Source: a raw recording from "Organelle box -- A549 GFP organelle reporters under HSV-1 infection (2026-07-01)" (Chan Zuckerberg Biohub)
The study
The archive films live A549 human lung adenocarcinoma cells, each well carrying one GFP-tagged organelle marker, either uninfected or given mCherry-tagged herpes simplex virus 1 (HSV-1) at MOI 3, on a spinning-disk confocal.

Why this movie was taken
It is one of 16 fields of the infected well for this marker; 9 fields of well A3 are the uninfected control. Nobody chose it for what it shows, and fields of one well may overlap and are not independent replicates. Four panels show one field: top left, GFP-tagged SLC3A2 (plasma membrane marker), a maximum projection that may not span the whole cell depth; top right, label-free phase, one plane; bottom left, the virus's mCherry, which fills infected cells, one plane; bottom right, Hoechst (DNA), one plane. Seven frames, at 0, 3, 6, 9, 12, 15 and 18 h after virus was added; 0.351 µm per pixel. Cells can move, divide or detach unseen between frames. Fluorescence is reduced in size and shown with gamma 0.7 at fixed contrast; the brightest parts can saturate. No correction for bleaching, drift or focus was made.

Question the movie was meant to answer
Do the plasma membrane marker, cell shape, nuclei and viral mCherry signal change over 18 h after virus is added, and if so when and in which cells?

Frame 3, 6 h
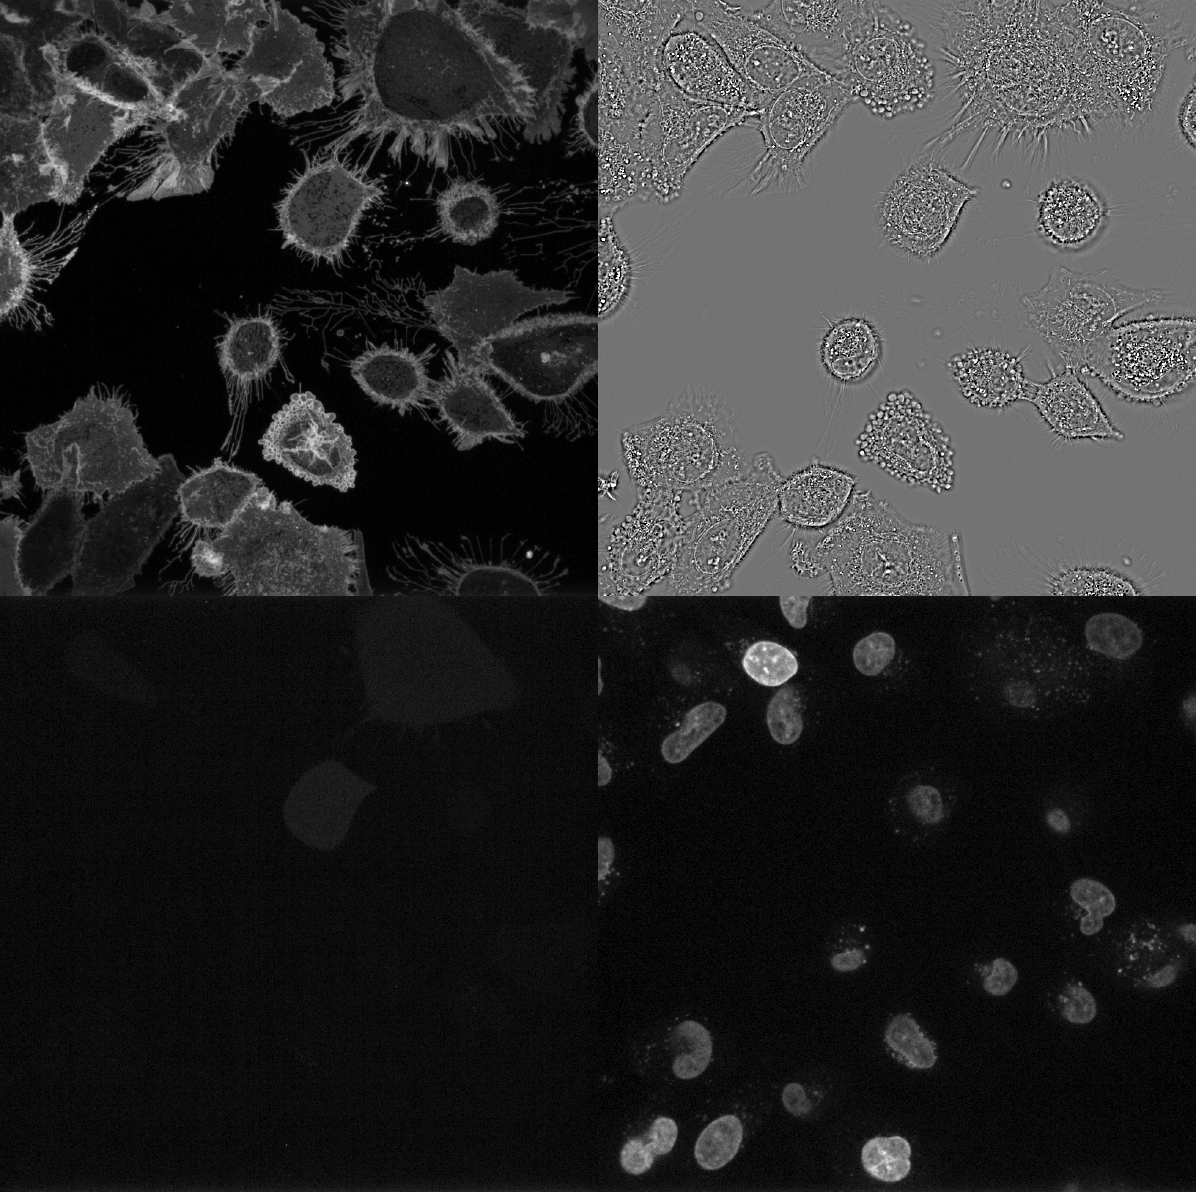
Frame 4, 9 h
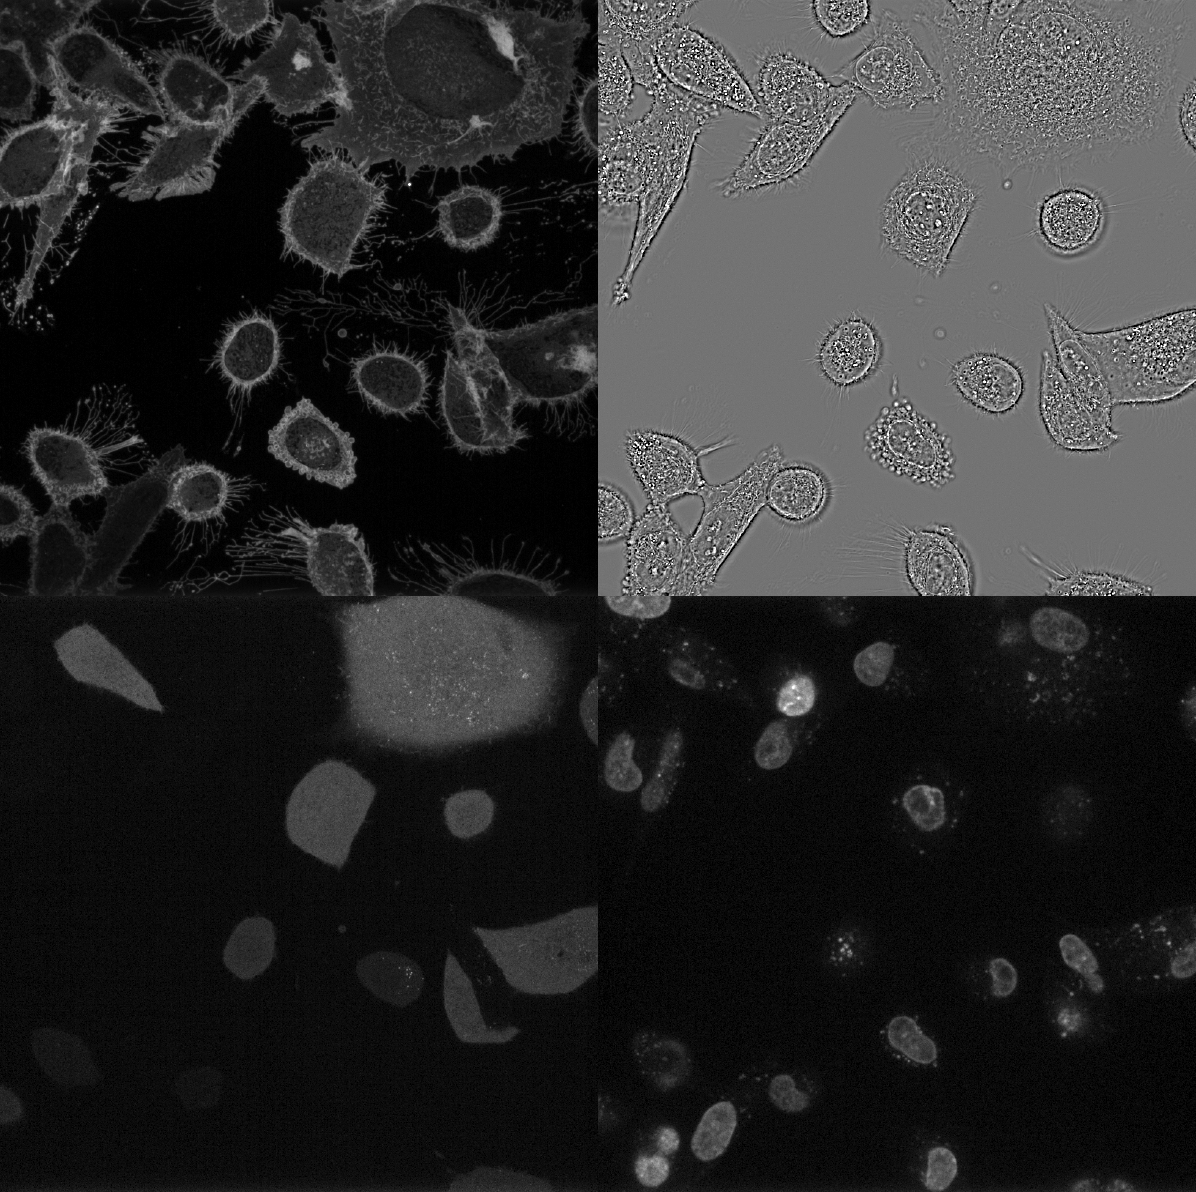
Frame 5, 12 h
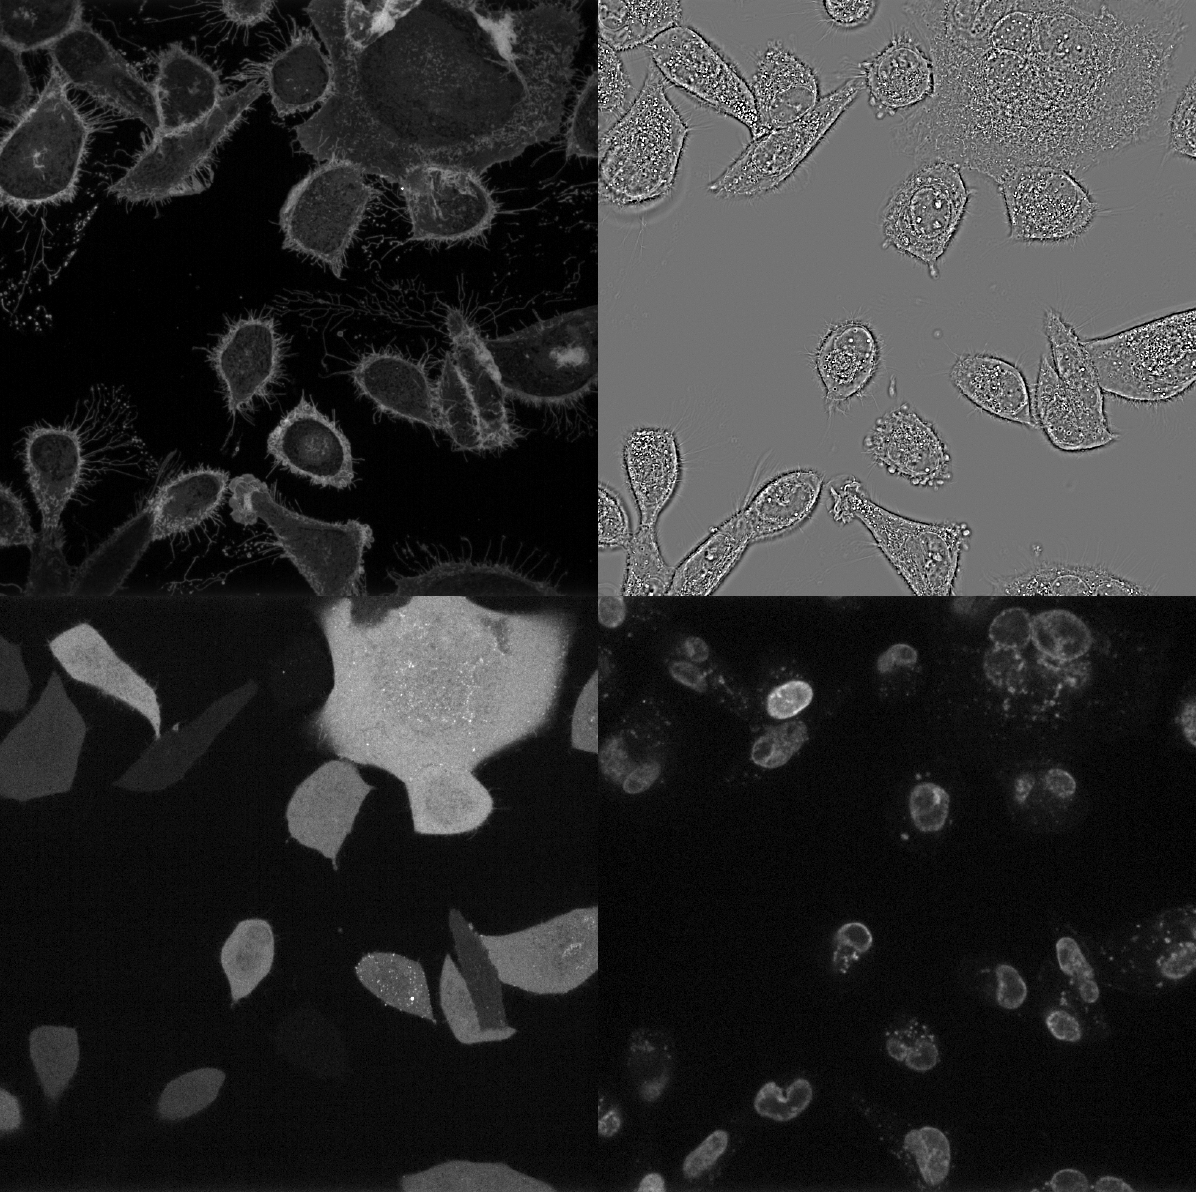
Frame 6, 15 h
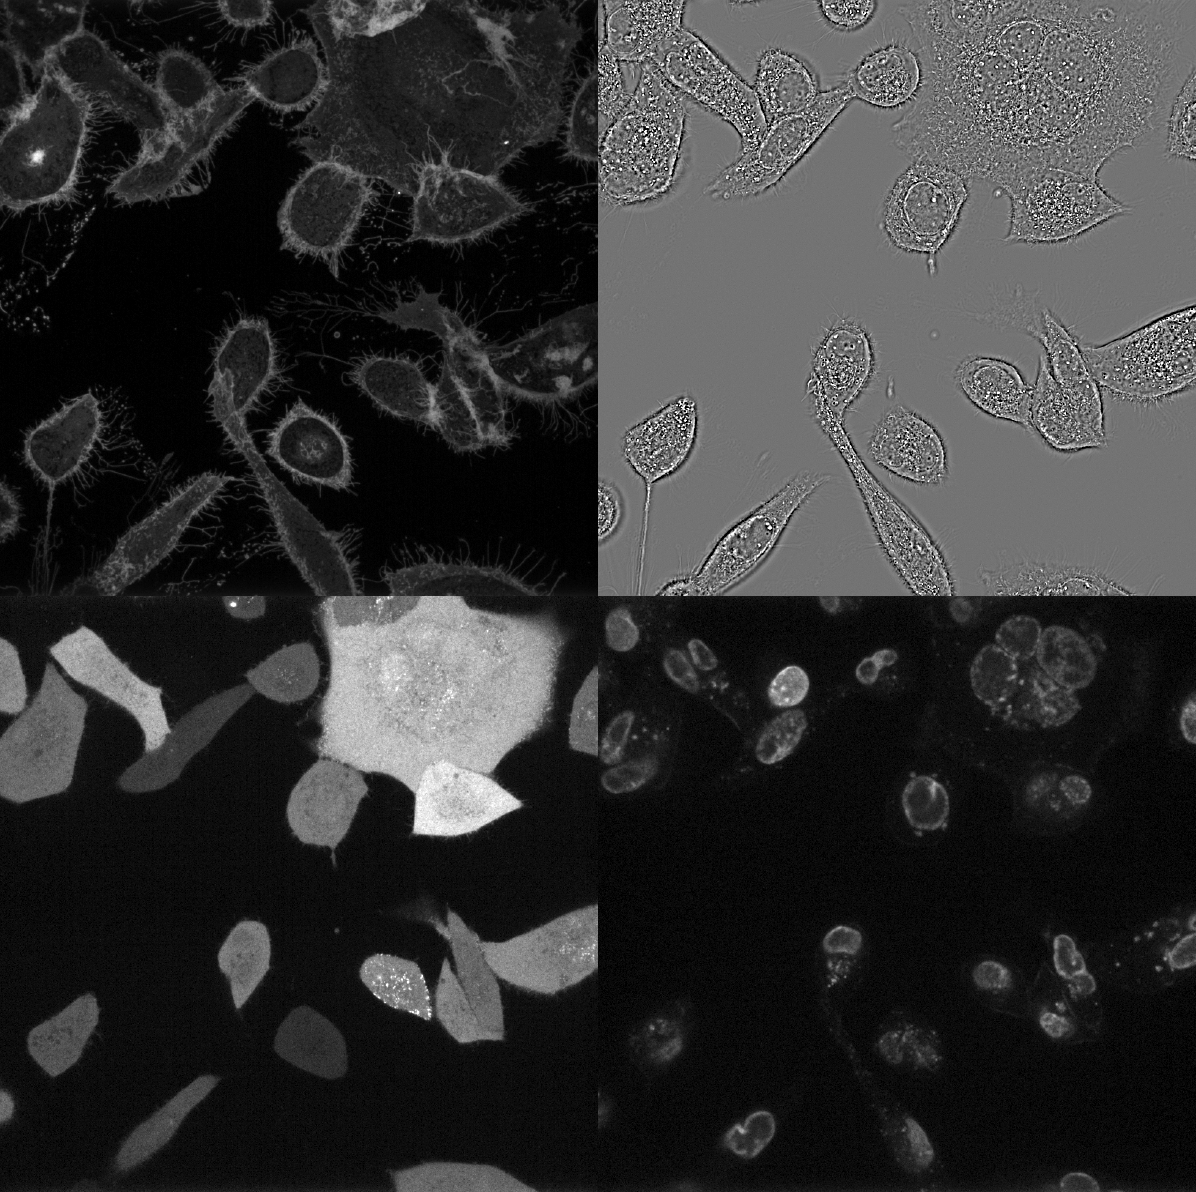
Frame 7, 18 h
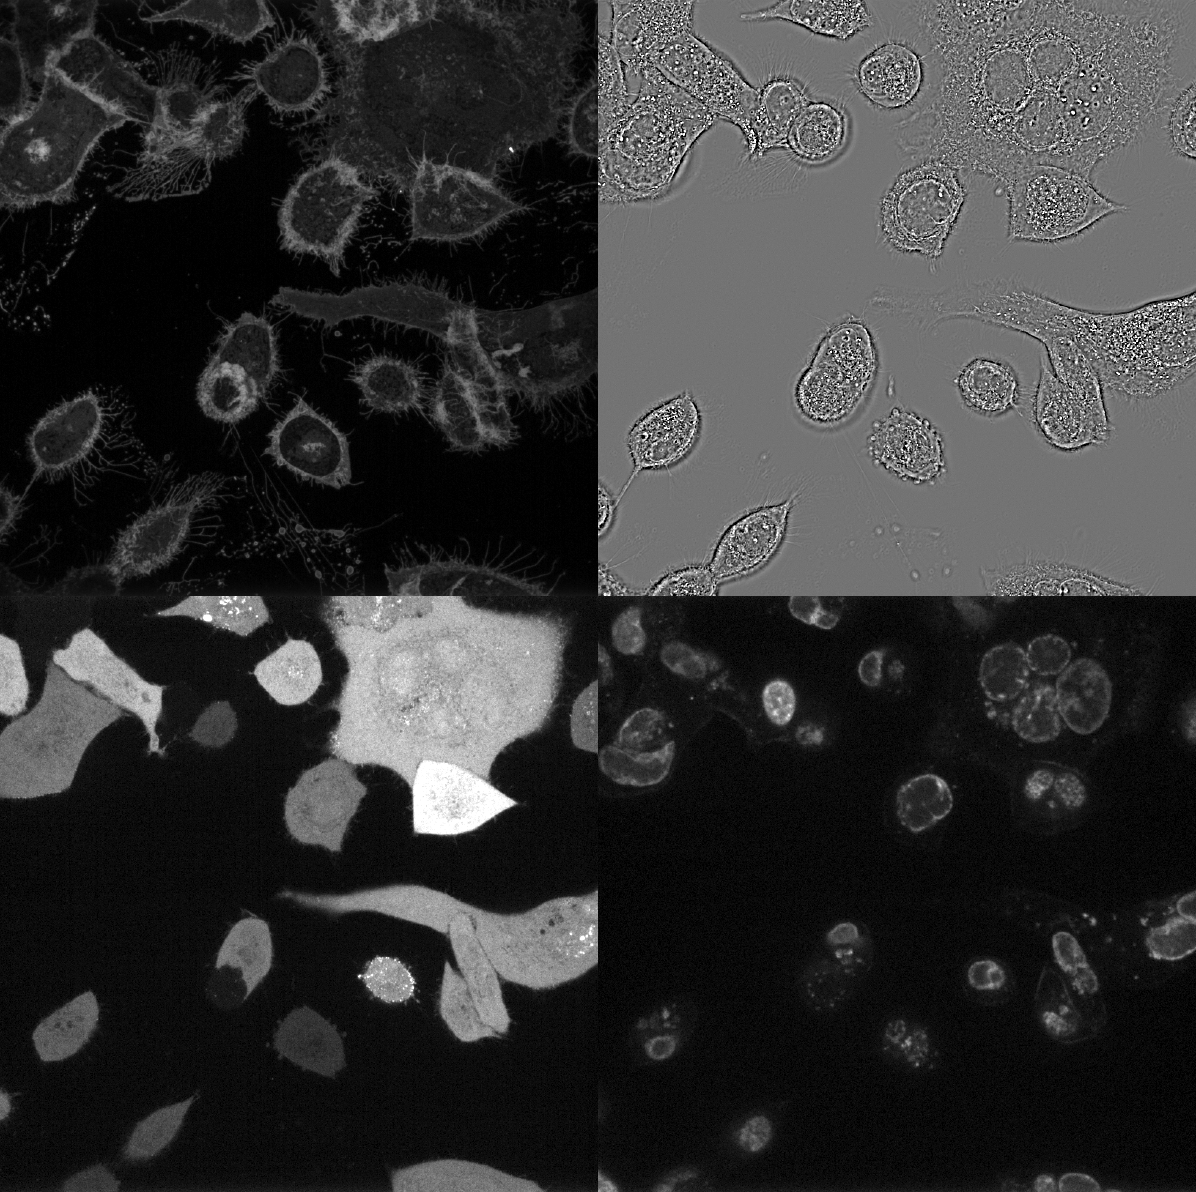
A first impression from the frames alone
A nearly mCherry-negative cell rounds into a notch of an infected neighbour, a possible early cell-in-cell (engulfment) event. Seen: at 15 h the bottom cell is stretched and touches the infected cell above it. At 18 h it has left its old ground, leaving beaded fibres. The infected cell's mCherry now has a sharp, nearly unlabelled bite, the SLC3A2 panel shows a strong ring-like profile within the joint outline, and phase shows one smooth oval. Known: in entosis and related cell-in-cell events, a detached, contractile cell is taken into a neighbour. Inference: loss of adhesion in an infected culture could feed such invasion and bring a low-expressing cell inside an infected one. Overlap or side-by-side rounding remains a serious alternative.

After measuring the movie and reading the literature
Infected cell rounds up against neighbour, not inside
In a herpes-infected culture, a stretched cell appears to have pulled itself up to a brighter infected neighbour and rounded into a notch in it, but in the one plane available no more than about half of its outline faced the neighbour, so nothing shows that it was swallowed, although the start of such an event cannot be ruled out.

Late in HSV-1 infection, A549 cells in this well retract, leave fibres and round up. The flagged event, one of one, looks like such a retraction, ending in a notch of an infected neighbour. The decisive test, a z-section at 18 h, cannot be run on these movies, and there is no later frame.

Seen. At 15 h a thin cell with no measurable viral mCherry lies with its tip on a bright infected cell. At 18 h its ground holds only beaded fibres, and a round profile about 15 µm across in the mCherry plane fills a sharp notch. It is weakly mCherry-positive (9 against 3 for background and about 73 for the neighbour), evenly across its width, so probably through its own late expression, not glare. That it is the same cell is inferred.

Is it inside? Four measurements put 0.39-0.48 of its outline against the neighbour, and no mCherry rim covers the free side. The thick SLC3A2 ring had been offered as a sign of enclosure. On the free side it reaches about 7 px beyond the mCherry edge, within the 4-10 px of 11 isolated profiles, so it needs no wrapping. On the contact side it is 1.6 times brighter and lies over neighbour mCherry. Two membranes at different depths would do this, by overlap or by invagination; a projection cannot tell which.

Do such pairs go further? I followed three hand-picked contacts in the same well; none became fully enclosed. The closest look-alike, in B3_9, has the same ring asymmetry (64 and 91), stays side by side for nine hours and turns brightly positive itself. It touches the field edge. Against my reading, a dim cell in B3_1 sits deeper, with 0.74, 0.66 and 0.62 of its outline facing brighter cells at 12, 15 and 18 h; more than one neighbour may contribute at 12 h. It does not progress, yet it shows that contact of over half the outline occurs here. Other contacts reached 0.51. I made no blind count, and uninfected fields have no mCherry for this test, so a link to infection is untested.

Conclusion. Retraction and rounding against, over or under the neighbour is best supported (about 0.75), with its cause untested. Early partial invagination remains possible (about 0.15). Cytopathic shape change in live HSV-1-infected cells is known (PMC6249643), and entosis papers describe enclosure and a vacuole. My word-matching searches found no HSV-1 cell-in-cell report, which is weak evidence of absence. The record has no paper; its raw GFP stack could decide.

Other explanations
1. Early entosis or other partial invagination: about 0.15. For: sharp concave notch, rounded guest, brighter contact-side ring, deeper bays in B3_1. Against: no more than about half of the outline enclosed in the plane, no vacuole seen, 0 of 3 followed contacts became enclosed.
2. Fragment of the bottom cell, or another cell that moved in: about 0.06. For: 3 h gap; no clear nucleus in the one-plane Hoechst, only haze and puncta. Against: fibres point to the pair, and a rounded cell's nucleus can lie out of plane.
3. Fusion or mCherry transfer from the neighbour: about 0.04. For: mCherry first appears after contact. Against: steep boundary step with a flat low level beyond it; late own expression fits, as another cell in the main movie switched on by 12 h.
4. Vacuole or focus hole in the neighbour: near 0; it has its own membrane ring and texture.

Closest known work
Nearest paper opened: PMC6249643 (passages). Live label-free imaging of HeLa cells with HSV-1-GFP; cytopathic effect from 8-10 h, rounding and contraction described mainly for vaccinia. Same: late shape change in live infected cells. Differs: cell line; no neighbour contact or engulfment in the passages read.
PMC5505699 (passages): mitotic rounding and de-adhesion drive entosis, with partial and complete structures in taxol-treated MCF7. Differs: no virus, z-stacks used.
PMC12524069 (passages): entosis in MCF7 and BxPC3 as detachment, adhesion, contractility and entotic vacuole. Differs: no virus.
PMC9102690: searched for virus, viral, A549; no match.
Not opened: PMC4690882, PMC8684830, PMC10787830.
Left as new: only the untested possibility of partial cell-in-cell entry in HSV-1-infected A549 cells; searches found no such report, but they match words in titles and abstracts only.

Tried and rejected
Glare from the neighbour as source of the disc mCherry: rejected by distance-matched pixels. Saturation: none.
Ring as proof of wrapping: rejected for the free side by the isolated-cell comparison; not decided on the contact side.
My earlier statement that the ring is much the same all round is corrected: the contact side is 1.6 times brighter.
Projection and excerpting: SLC3A2 is a maximum projection and mCherry one plane, so stacked cells can look nested; the notch itself is in a single plane and is not made by projection. The 3 h spacing can join unrelated states.
Not used: contact fractions of the other B3_1 pair at 15 and 18 h (segmentation leaked), which at 12 h was 0.51; fixed-centre rays on the moving B3_1 cell, replaced by a check. A second static contact in B3_9 at 18 h gave 0.51 and 0.57. No blind field-wide or control count was made.

